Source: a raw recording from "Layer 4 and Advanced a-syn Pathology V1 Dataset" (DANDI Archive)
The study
Alpha-synuclein preformed fibrils, which seed Lewy-like aggregates, were injected into mouse primary visual cortex (V1). Neuronal calcium was imaged in vivo to follow layer 4 activity at 3-6 months and, in another mouse line, activity at advanced pathology.

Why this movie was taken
It is a visual stimulation run (labelled DG, read as drifting gratings) in a live Scnn1a-Cre:GCaMP8s mouse, 6 months after injection. The file does not say whether this mouse got fibrils or was a control, and stimulus times are not stored. Two-photon GCaMP8s, mainly in layer 4 excitatory neurons, brightens when they fire; it does not label aggregates. Left: fluorescence, fixed contrast. Right: same field, dF/F above each pixel's 30th percentile in this clip, 0% (black) to +60% (white); fine speckle is noise, embossed edges are tissue motion. Imaged at 10 Hz, 4 raw frames averaged: 150 frames, 0.4 s apart, 0-59.6 s, cut from a longer run (raw frames 142-741 of 1500). Rigidly aligned and smoothed; bleaching not corrected. Averaging blurs fast transients. Scale not recorded; orientation may be rotated or mirrored.

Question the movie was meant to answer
Which cells in this field, if any, change in calcium signal during the run, when, and are the changes shared or independent?

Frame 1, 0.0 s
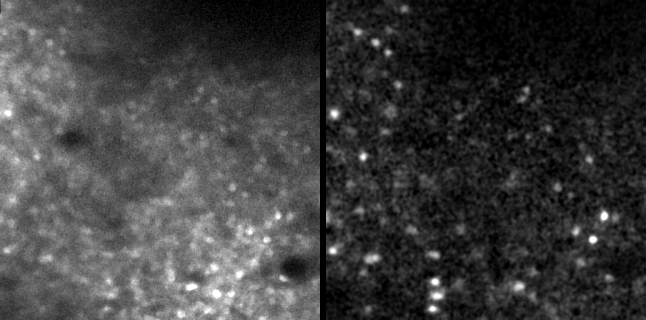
The tissue is primary visual cortex of a live mouse, where layer 4 excitatory neurons carrying GCaMP8s receive visual drive from the thalamus and pass it to other cortical layers and neighbouring layer 4 cells. When such a neuron fires, calcium enters through voltage-gated channels and binds the sensor, so its soma brightens and then fades as calcium is pumped out. In mouse V1 generally, many of these cells prefer particular grating orientations or directions, so drifting gratings should recruit different subsets in turn. The wider study asks whether seeded alpha-synuclein pathology alters this activity, but this animal's treatment is unknown and aggregates are not labelled.

The network is already active as the clip opens, partway through the run. One to two dozen compact, soma-sized spots stand clearly above their own baselines, some near the +60% ceiling, while most of the tissue stays near zero. Active cells are scattered, with a small cluster of three or four closely spaced ones, so firing is sparse rather than field-wide. Diffuse fluorescence between somata is probably neuropil and out-of-focus cells; two dark, unlabelled holes are probably blood vessels, and the dim region may be shadowed or poorly labelled. One frame cannot separate grating responses from spontaneous firing.

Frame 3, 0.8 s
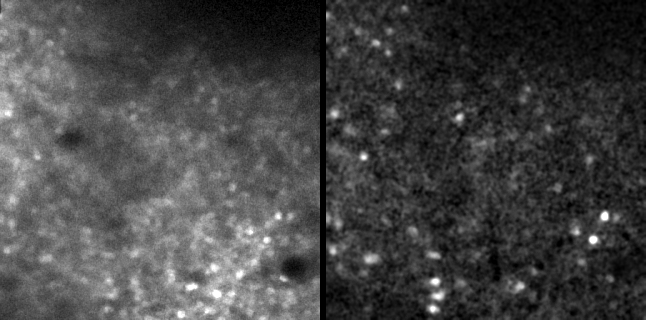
Neighbouring neurons are now moving in different directions, which points to largely independent firing. One cell in the upper middle of the field, barely above baseline at the start, brightens in each successive frame, as expected if a burst of spikes is loading it with calcium faster than it can be cleared. Meanwhile the small group near the upper left corner and cells along the left edge fade over the same 0.8 s, probably because their firing has slowed or stopped and calcium is being pumped out.

The closely spaced bottom cluster and the bright pair near the larger vessel hold their signal. GCaMP8s decays quickly enough that such a plateau probably needs continued spiking, although persistently raised calcium would look the same.

Between the somata, dF/F also lifts weakly and broadly. That could be shared input activating axons and dendrites in the neuropil, but a slight focus shift is possible, and without stimulus times neither change can be tied to a grating.

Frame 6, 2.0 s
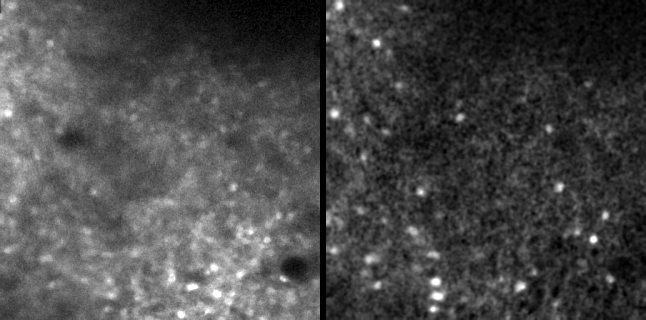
The set of active layer 4 neurons is turning over cell by cell. A neuron in the centre-left of the field, silent through 1.2 s, switches on by 1.6 s and stays bright. Such an abrupt onset fits a burst of spikes opening calcium channels within one averaged frame. A cell to its right instead climbs over several frames, probably because repeated spiking adds calcium before the last load is cleared.

Other cells decline on their own schedules. The pair near the larger vessel parts company: the upper neuron fades after 1.2 s while its neighbour stays higher for longer, so their earlier plateau did not mean locked firing. The upper-middle cell that had been rising also weakens, and one in the upper-left group brightens again.

Different orientation preferences or separate spontaneous inputs could both produce this staggered pattern, while the bottom cluster largely persists. Beneath it, the broad lift between the somata keeps building to about 5% more raw light than at the start. That is small beside the somatic changes, but it is a field-wide rise rather than a passing flicker; shared activity in axons and dendrites or a focus shift could cause it.

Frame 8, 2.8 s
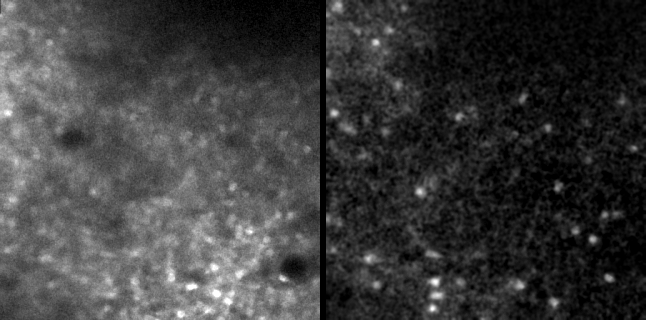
The whole field now dims, and individual neurons change against that shared background. From 2.0 to 3.2 s the tissue loses about 9% of its light, with left and right sides falling alike. Reduced common input to axons and dendrites would do this, but light from the vessel lumens falls by a similar fraction, so a focus or brightness change is a real possibility.

The lower neuron of the vessel pair drops beyond this background, from about 65% to 40% above its surroundings between 1.6 and 2.8 s, so its firing has probably slowed and calcium is being cleared. The cell that had been climbing farther from the vessel looks dimmer too, but it holds steady relative to its surroundings; its apparent fall is the field's.

Not every neuron follows. One soma near the bottom edge, inconspicuous at 2.0 s, appears at 2.4 s and persists, as does a weaker one in the upper right, so new spiking is likely in these cells. The centre-left neuron dips and recovers, and the bottom cluster stays active.

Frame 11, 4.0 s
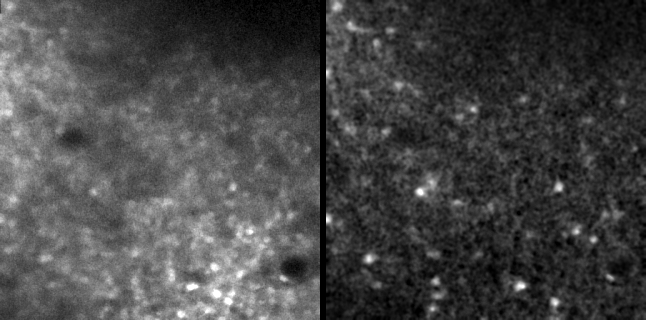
The closely spaced neurons of the bottom cluster now begin to lose signal together, ending a plateau held since the clip began. They stay bright through 3.2 s and dim from 3.6 s to roughly two-thirds of their early strength. They dim even as the field around them brightens and other bottom cells hold, so a loss of shared local drive is plausible, although tissue movement could also affect such tightly packed cells.

Beside the persistently active centre-left neuron, a diffuse neighbour that had glimmered earlier is clearly lit by 3.6 s and stays on, while the neuron itself brightens at 4.0 s. They overlap in activity without sharing an onset. A lower-left neuron also strengthens from 3.2 s, while one near the left edge fades.

The surrounding field recovers by about 9% between 3.2 and 4.0 s. Renewed shared input to axons and dendrites could cause this, but the unlabelled vessel lumens regain light in similar proportion, so out-of-focus light or a brightness change must be involved. That reversal makes the earlier dimming look like a brief fluctuation rather than a sustained withdrawal of drive.

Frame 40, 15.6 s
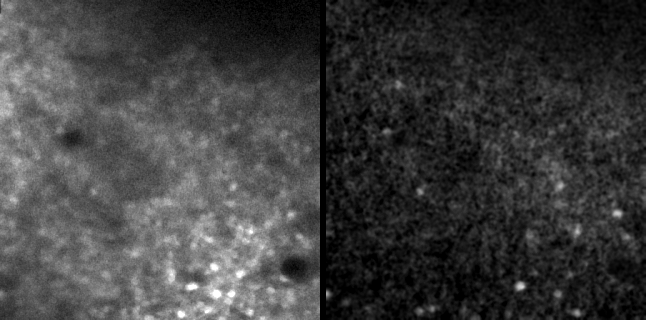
The layer 4 field brightens and dims as a whole, with three peaks near 5.6, 8.8 and 13.2-13.6 s, the last slightly the strongest, and near-dark troughs between. In the last one the field is quiet at 12.0 s, peaks by 13.2 s and is almost dark by 15.2 s. The rise is stronger on the left, but both sides rise and fall together at this frame rate, so no sweep across cortex can be resolved. Shared input to many axons and dendrites could produce these swings. However, the vessel lumens gain light in the same proportion, about 15%, so calcium cannot be separated from a focus or brightness change.

Some neurons rise beyond the background with the last swing. The centre-left neuron and one at the left edge climb from about 12.4 s and fade by 14-15 s, so common input may push them to spike. Others keep their own course. A bottom neuron stays bright throughout. One near the bottom edge, beside the old cluster, switches on near 11 s in a quiet phase and outlasts the swing's rise. A cell above the larger vessel comes on at 14.4 s as the field dims.

Compared with 4.0 s, fewer somata are active. The lower-left neuron, the centre-left neuron's diffuse neighbour and most of the upper-left group are quiet, and the bottom-edge cell that came on at 2.4 s stayed active until about 11 s. Gratings or arousal could drive the shared swings.

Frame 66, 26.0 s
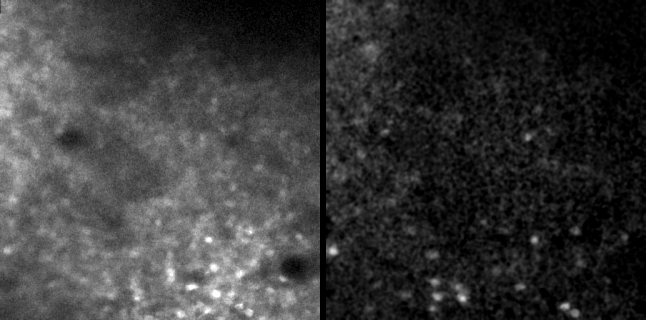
Layer 4 neurons fire in succession, and the bottom cluster that opened the clip is recruited again. First comes a strong field-wide swing at 17.2-18.0 s, about 16% above the average light, which lingers in the upper right until about 18.8 s. A neuron on the left is bright at 18.4 s. One near the lower-left edge then climbs to the display ceiling around 20.4-21.2 s and fades by about 25 s, as sustained spiking followed by calcium clearance would.

Near the bottom edge, the lowest cell of the old cluster has been active again since about 14-16 s. Its neighbours join together at 23.2-23.6 s and stay bright to 25.2 s, while an adjacent cell strengthens from 24.4 s and peaks as they weaken. Shared thalamic or recurrent input could recruit such neighbours, with different thresholds or tuning staggering them; weak local clustering of similar tuning is known in mouse V1 (PMC4974656). The same cells firing together twice makes chance overlap less likely.

A neuron farther toward the larger vessel is modestly active from 22.4 s, reaches the ceiling at 24.0-24.8 s, then fades by 26.0 s. The field lifts broadly only at 25.6 s, so strong somatic firing does not require a field-wide surge. A left-edge neuron remains active after the lift, and a bottom pair near the vessel brightens late.

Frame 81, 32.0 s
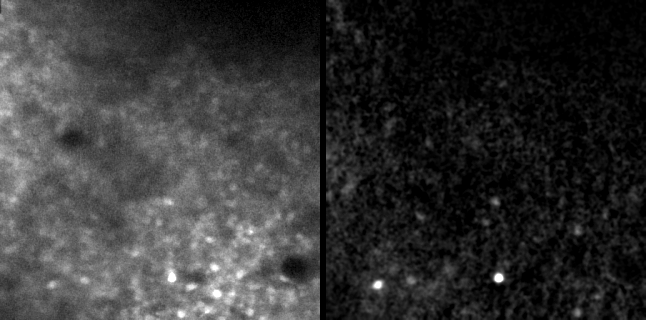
Two well-separated layer 4 neurons near the bottom edge now dominate. Both are inconspicuous at 28.8 s, bright by 29.2-29.6 s, and still strong at 32.0 s. GCaMP8s would normally fade sooner than this, so both probably keep spiking. Their onsets agree to within about one frame, which suggests common input or similar tuning. Yet the left one of the pair is the lower-left neuron that fired at about 18-25 s, when its partner was silent, so they are not simply locked.

They switch on as the field brightens, most strongly on the left and in the lower half, with a peak at 29.2 s. That lift collapses by 30.4 s while the pair stays bright, so a shared swing may help recruit these neurons, but their sustained firing does not need it. The near-total darkness at 26.4-26.8, 30.4 and 31.6 s is a dimming of the whole field. Around 30.4 s, steadily bright somata and the vessel lumens lose light much as the tissue does, so it need not mean reduced drive; a brief focus or brightness shift is possible.

Other neurons follow their own timing. The bottom cluster lingers to about 29 s and then goes quiet, as does the left-edge cell active at 26.0 s. The neuron toward the larger vessel that peaked at 24 s fires again around 28.0 s and fades, and two mid-field neighbours are strongest near 29.6-30.0 s.

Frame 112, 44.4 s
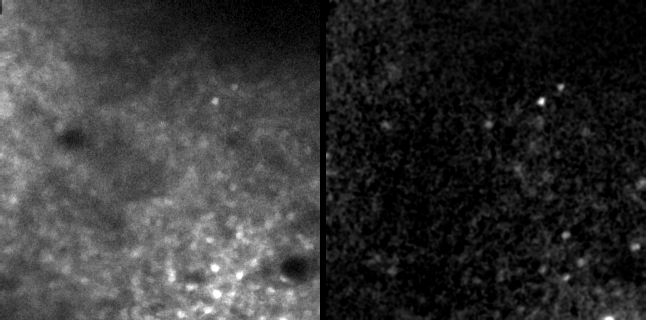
The layer 4 network has passed through a sparse spell and then recruited a new, widely scattered set of neurons. The dominant bottom pair stays strong until about 34 s and fades together over the next few seconds, so their matched firing lasted about 5 s. Few other somata are active from then to about 42 s, though the centre-left neuron is active again, most clearly around 36-38 s.

The field is dark at 38.0-39.2 s, lifts weakly at 40.8-41.6 s, sinks by 42.4-42.8 s, then brightens by about 23% to 44.0 s. The vessel lumens brighten almost as much, so this rise cannot be assigned to calcium in axons and dendrites alone; scattered light, focus or brightness may contribute.

Neurons join the swing at different times. A cell just above the larger vessel is already faintly active at 42.4 s and bright by 43.2 s. An upper-middle neuron, not the one that rose at 0.8 s, follows at 43.2 s, and its neighbour and several cells near the vessel are on by 44.0 s. As the field dims at 44.4 s most hold on, while a mid-field cell fades sharply. Shared drive may help trigger firing, with each neuron's own inputs setting its onset and duration.

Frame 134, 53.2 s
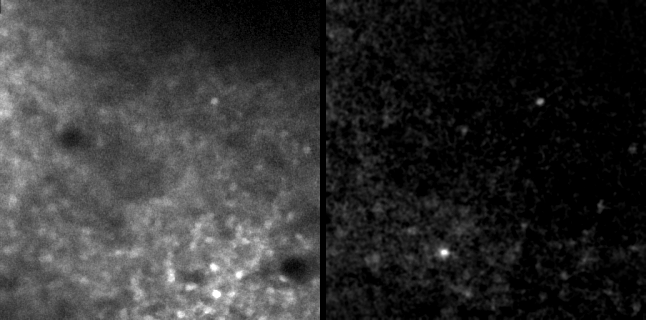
Layer 4 neurons near the larger vessel take over first, then the whole field dims and recovers and a few neurons take turns. At about 45 s several cells between mid-field and the vessel switch on together and fade at different times over the following seconds. A small tissue shift at 45.2-46.8 s does not explain such compact, lasting signals. The field then falls about 19% below its average at 48.4 s and regains about a third of its light by 49.6 s. The vessel lumens follow that recovery closely, so it cannot be read as neural drive alone. It collapses by 50.4 s, with the right side keeping a faint signal longest, through 51.2 s; uneven activity or a slight tilt in focus could do that.

A mid-field neuron is on by 49.2 s and wanes after 51 s. A second, nearer the vessel, comes on at 49.6 s, peaks at 51.2 s after the field has dimmed, then fades by 53.2 s. A third, in the lower half, appears at 49.6 s, weakens, then rebuilds from 51.6 s to become the brightest cell. Their near-coincident onsets could reflect common drive, with separate later inputs sustaining or re-exciting them.

The upper-middle neuron that came on at 43.2 s stays lit for several seconds, is faint during the swing, and is active again from 50.8 s onward, but most cells lit at 44.4 s are quiet.

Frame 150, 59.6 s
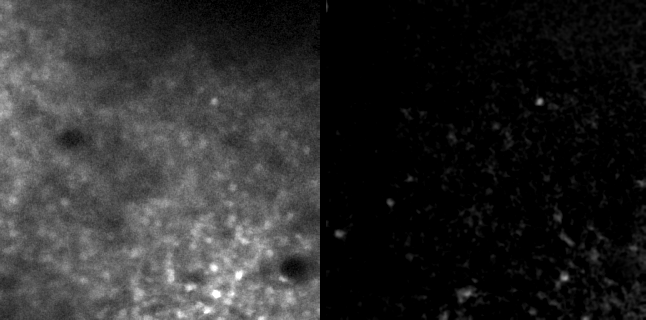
The upper-middle neuron gives its strongest response, and the layer 4 field goes through one more shared swing before dimming to the low level already seen near 48.4 s. That neuron peaks at 55.6-56.0 s, about 60% above its surroundings, early in the swing. The field strengthens through 57.2 s and collapses by 58.0 s, with the left side fading last. Common drive to axons and dendrites could contribute, but streaked edges around the smaller vessel at 57-58 s show tissue movement. Since the right side faded last in the previous swing, there is no consistent direction across cortex.

Individual neurons keep their own timing. The lower-half cell that dominated at 53.2 s fades as the swing builds. A bottom-edge cell, active early in the clip and again around 45-47 s, fires a third time from about 54 s. Of two centre-left neighbours, one is on from 54 s and outlasts the swing, probably through continued spiking; the other joins by 56.0 s and fades from 57.2 s. A left-edge neuron appears only at 58.4 s, after the collapse, and still shows through the final darkness.

From 57.2 to 58.8 s the field loses about 26% of its light, and steadily bright somata and the vessel lumens lose nearly the same fraction. The upper-middle neuron stays above its surroundings throughout, so the darkness at 58.8-59.2 s is a focus, brightness or shared background change, not silence. Overall, somatic timing is mostly cell-specific, with shared fluctuations superimposed.

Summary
Layer 4 excitatory neurons turn thalamic and local input into spikes, and GCaMP8s reports the calcium that enters with them. At 0 s about two dozen neurons were active, including a tight bottom cluster. A centre-left cell switched on at 1.6 s, while a cell pair near the larger vessel separated by 2.0 s. The cluster dimmed from about 3.6 s and was recruited again at about 23.6 s. A lower-left neuron fired alone at about 18-25 s, then with a distant partner from 29.2 s to about 34 s. Scattered upper and vessel-side cells followed at 43-47 s, and individual lower-half and upper-middle cells after 50 s.

Field-wide swings overlay this turnover, with peaks including 5.6, 8.8, 13.2, 17.6 (the largest), 25.6, 29.2, 44.0, 49.6 and 57.2 s. On average the unlabelled vessel lumens swing in proportion to the tissue. Lumens collect out-of-focus light, so this does not exclude neuropil calcium, but it leaves focus, blood absorption and brightness changes open.

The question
The movie answers this partly. Scattered somata clearly change relative to their own surroundings: the bottom cluster (0-4 s and about 23.6-29 s), centre-left neuron (from 1.6 s, near 13 s and again in the mid-30s), bottom pair (29.2-34 s), vessel-side cells (about 45-48 s) and upper-middle neuron (43-47 s, 50.8-58 s). Timing is mostly cell-specific: once each cell's surroundings are divided out, pairwise correlations average near zero. Some change is shared: three cluster cells rise and fall together, and the whole field swings with a recurring 4.0 s period. How much of that broad component is neural is unresolved. Without stimulus times or treatment identity, neither grating tuning nor an alpha-synuclein effect can be judged.

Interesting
1. Local co-activation repeats. Three cluster cells are active at 0-4 s and again from about 23.6 s. A fourth, at the bottom, also comes on by itself at 14-16 s and stays raised until the others join. Shared tuning or recurrent wiring could explain this; weak local clustering of tuning is known in mouse V1 (PMC4974656). I am moderately confident in the pattern, less in the cause; neuropil-corrected correlations and tuning across the full run would test it.

2. The shared swings are rhythmic and probably follow the stimulus cycle. Their strongest period is 4.0 s, and the phase is the same in both halves of the clip. The same period is the strongest in three other grating runs (one from this mouse, two from other mice), but absent from one further grating run and from this mouse's spontaneous run at 3 months. Other work has used 2 s blank plus 2 s grating (PMC10060165). The swings scale with tissue brightness, which argues against evenly added screen light. Visually driven neuropil, a stimulus-locked arousal or movement response, or a stimulus-locked change in collected light remain possible. Somatic onsets show no clear locking to this cycle. Confidence in the rhythm is high, in its link to the stimulus moderate, in a neural source low; stimulus logs, pupil, locomotion and a calcium-insensitive fluorophore would test it.

3. Activity drops early rather than thinning steadily. About 18 somata stand well above their surroundings in the first 4 s, 10 in the next 4 s, and between 1 and 7 in each later 4 s, without a continuing decline. The darkness at the end is field dimming. Adaptation or a change of state is possible, but the clip opens at an arbitrary moment, and the field lost about 6% of its light from first to last third, so bleaching or focal drift may contribute. Confidence in adaptation is low; event counts across the whole run and repeats would test it.

